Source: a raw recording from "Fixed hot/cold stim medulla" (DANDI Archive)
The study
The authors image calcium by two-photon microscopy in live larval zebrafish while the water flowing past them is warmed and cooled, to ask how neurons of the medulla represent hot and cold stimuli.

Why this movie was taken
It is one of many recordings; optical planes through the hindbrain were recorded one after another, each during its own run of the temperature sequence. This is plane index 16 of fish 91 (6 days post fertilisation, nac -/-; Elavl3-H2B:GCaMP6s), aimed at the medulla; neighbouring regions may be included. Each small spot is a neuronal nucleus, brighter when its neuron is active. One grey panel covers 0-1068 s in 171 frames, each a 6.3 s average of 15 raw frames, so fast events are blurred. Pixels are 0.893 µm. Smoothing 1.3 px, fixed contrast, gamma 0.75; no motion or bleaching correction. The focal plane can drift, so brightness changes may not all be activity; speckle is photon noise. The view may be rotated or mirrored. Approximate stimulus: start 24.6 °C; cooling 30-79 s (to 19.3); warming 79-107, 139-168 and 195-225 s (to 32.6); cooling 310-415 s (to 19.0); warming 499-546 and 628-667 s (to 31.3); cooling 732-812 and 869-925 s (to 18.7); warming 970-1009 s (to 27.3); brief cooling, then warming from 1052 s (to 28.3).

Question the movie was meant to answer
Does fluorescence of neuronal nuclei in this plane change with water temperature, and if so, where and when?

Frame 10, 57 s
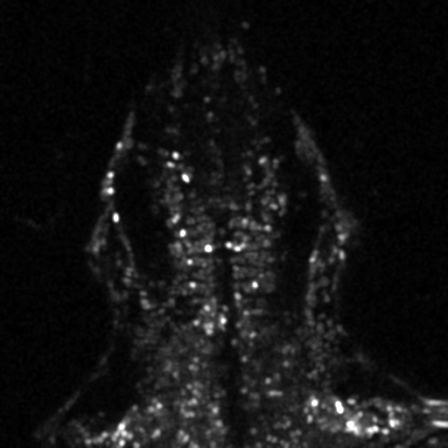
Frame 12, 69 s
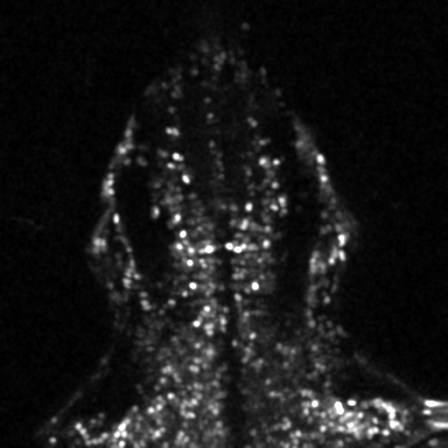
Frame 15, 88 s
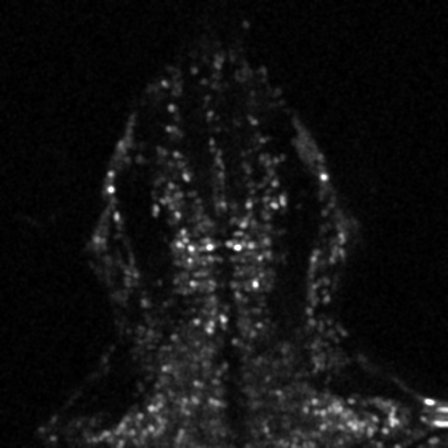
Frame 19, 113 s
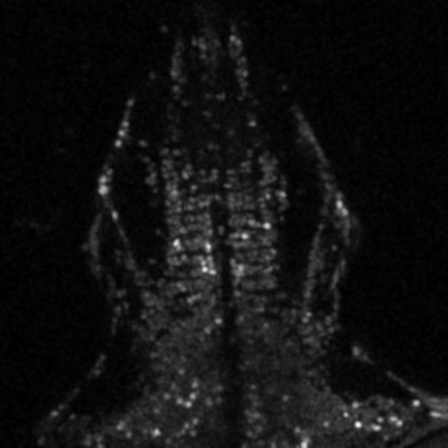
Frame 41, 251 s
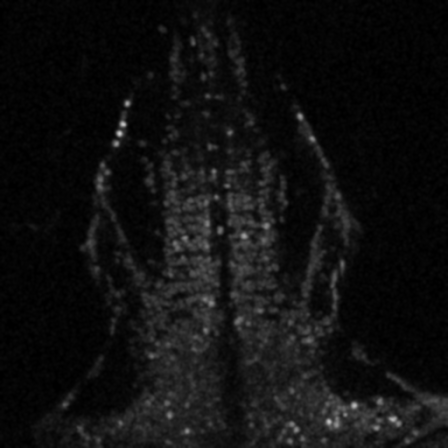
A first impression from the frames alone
A repeatable bilateral pair of cold neurons that outlasts the ramp. Two mirror-image nuclei are bright at the same places at 57 and 69 s, again at 892, 911 and 917 s, and both are visible at 446 to 484 s, where one is brighter. They remain visible at 967 s after cooling stops, yet are dim at comparable depths at 364, 823 and 854 s. The notes treat each episode separately; the matching positions suggest one individually recognisable pair, with early onset and longer persistence than the broad end. It is the best candidate here for a signal closer to cold level. The two cells differ in time course, so they may not be equivalent partners.

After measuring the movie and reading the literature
Two hindbrain neurons stay on in cold
In one young zebrafish, two mirror-placed hindbrain neurons lit up in all three coolings, and in the two coolings followed by a cold pause they were still lit during the pause, though partly fading, as many neighbouring neurons were too.

Limits first. Identity across fish, sensory origin and volume registration could not be tested, and a cold hold follows only two of the three coolings. In one of those two, the right cell's unsaturated flank signal fell to 0.43 of its value early in the hold.

Within those limits the observation is there. Two nuclei, each about 28 µm from the midline, brighten at the same pixels in three of three coolings. Below 21 °C the left exceeds three times baseline in 30 of 37 frames and the right in 37 of 37; above 23.8 °C neither does in any of 108 frames, excluding a five-frame whole-field flash.

The brain shifts in depth with temperature, so I compared cold frames with warm frames showing the same local structure, the pair masked. Ratios were 4.2-6.0, except 1.9 for the left cell during the second ramp; 110 control positions had medians of 1.2-1.4. The match is imperfect, but depth alone is an unlikely cause.

Both cells outlast the ramps: in the holds they stay above three times baseline in 11-12 of 12 and 7 of 7 frames. The wide caudal end keeps 0.42 of its signal across the third hold, the pair's flanks 0.79 (left) and 0.74 (right). In the second hold the left rises, 1.21, while the right drops to 0.43 and the caudal end to 0.28. A cold-level term fits much better than cooling rate alone, and adding rate helps slightly. Phasic-tonic is the fair description, with the right cell's tonic part less certain. On at mostly 21-24 °C and off at about 19-21 °C could reflect a rate component or sensor lag.

The pair is not exceptional. Of 85 peaks responding in all three coolings, retention ranks it 38th and 18th, the latter inflated by saturation. It is the only mirror pair among 22 strong tonic candidates, which chance often produces (p 0.36); mirror pairing is mildly above chance only among all 53 strong cold cells. The late left cell in the second cooling coincides with the deepest excursion, so non-equivalent partners are not shown. Plane 14 shows faint matching spots, not a secure repeat; other fish could not be matched.

Frames are 6.3 s averages, which could make bursts look sustained but cannot create 7-12 consecutive bright frames. The record has no paper text. Nearest opened work describes sustained cold-level neurons in flies and cold-selective spinal neurons in mice. What remains is a zebrafish hindbrain example, from one fish; mechanism is untested.

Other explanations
1) Focal drift alone. Drift is large and follows temperature. Against: depth-matched ratios well above controls. For: the match is imperfect, and in the cooling 3 hold 2 and 3 of 110 control positions equal the left and right cell (controls include other cold neurons). About 10%.
2) Left-right difference in cooling 2 is mostly depth. For: the left is dim at the extreme excursion and rises as depth returns at 433-446 s; in plane 14 the left spot is brighter than the right at that time. Against: local structure at frames 62-68 matches frames 14 and 147 at 0.67-0.82, when the left was bright. The depth-matched left ratio there is only 1.9, with 31 of 110 controls as high. About 65%; a true difference in the cells remains possible.
3) The right cell's apparent hold in cooling 2 is contaminated by saturation and neighbours. Flank signal falls from 67 at frame 71 to 27 at frame 79 while depth also shifts. Undecided.
4) Different cells at the same place in successive coolings. Against: 1-2 px constancy and similar local pattern; no volume registration was possible. About 10%.
5) Motor, flow or arousal activity accompanying cold. No behavioural trace in the material; 15-20%, untested. A purely global thermal effect on the indicator would not select single nuclei (control medians 1.2-1.4).
6) Chance mirror placement. Tonic cells alone p 0.36; among 53 strong three-cooling cells 6 mirror pairs against 2.3 expected, p 0.024, so symmetry is mildly supported for the population, not for this pair specially.

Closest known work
Nearest opened: PMC10624821 (opened; passages only). Drosophila thermosensory projection neurons; it describes, citing Alpert 2020 (not read), non-adapting TPN-II cells whose firing scales with absolute temperature in the cold range, against transient ON cells. Same: sustained cold-level and transient signals in central thermosensory cells. Differs: insect, electrophysiology, identified types; our cells partly adapt.
PMC13171105 (opened; passages only): mouse cold-selective lamina I projection neurons with Trpm8 input. Same: central vertebrate cold-selective neurons. Differs: spinal cord, mouse; no hold analysis in the passages read.
PMC10572325 (abstract only): fly larval cold nociceptors burst during a fast temperature drop.
Left as new, if anything: an example of cold-sustained nuclei in the larval zebrafish hindbrain, from one fish. Larval zebrafish heat studies by Haesemeyer and colleagues are recalled only; the searches did not find them, and one guessed id was not in the collection.

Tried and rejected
Registering plane 12: similarity at most 0.59 with spurious shifts. Best-depth lookup for plane 14 always preferred warm, shallower main frames, with similarity about 0.7 at the pair's depth, so only coordinates and intensity are reported. Raw disc means for adaptation: saturated centres hide decay, replaced by flank pixels. Hold/ramp index over all peaks mixes depth with activity, so counts (85 of 167 respond in all three; 30 with index above 0.6 in both holds) are rough. The mirror-pair test for the tonic cells was negative. Earlier wording that the rise was five- to eightfold is corrected to five- to tenfold.
Averaging, excerpting: each frame is a 6.3 s mean of 15 raw frames, so fast firing, brief movement or intermittent bursts could look sustained and onset order within about 6 s is unreliable. It cannot create a signal lasting 7 or 12 consecutive frames. Single-plane imaging without motion correction, display gamma and clipping could alter amplitudes and persistence. The excerpt drops only the last 11 raw frames.

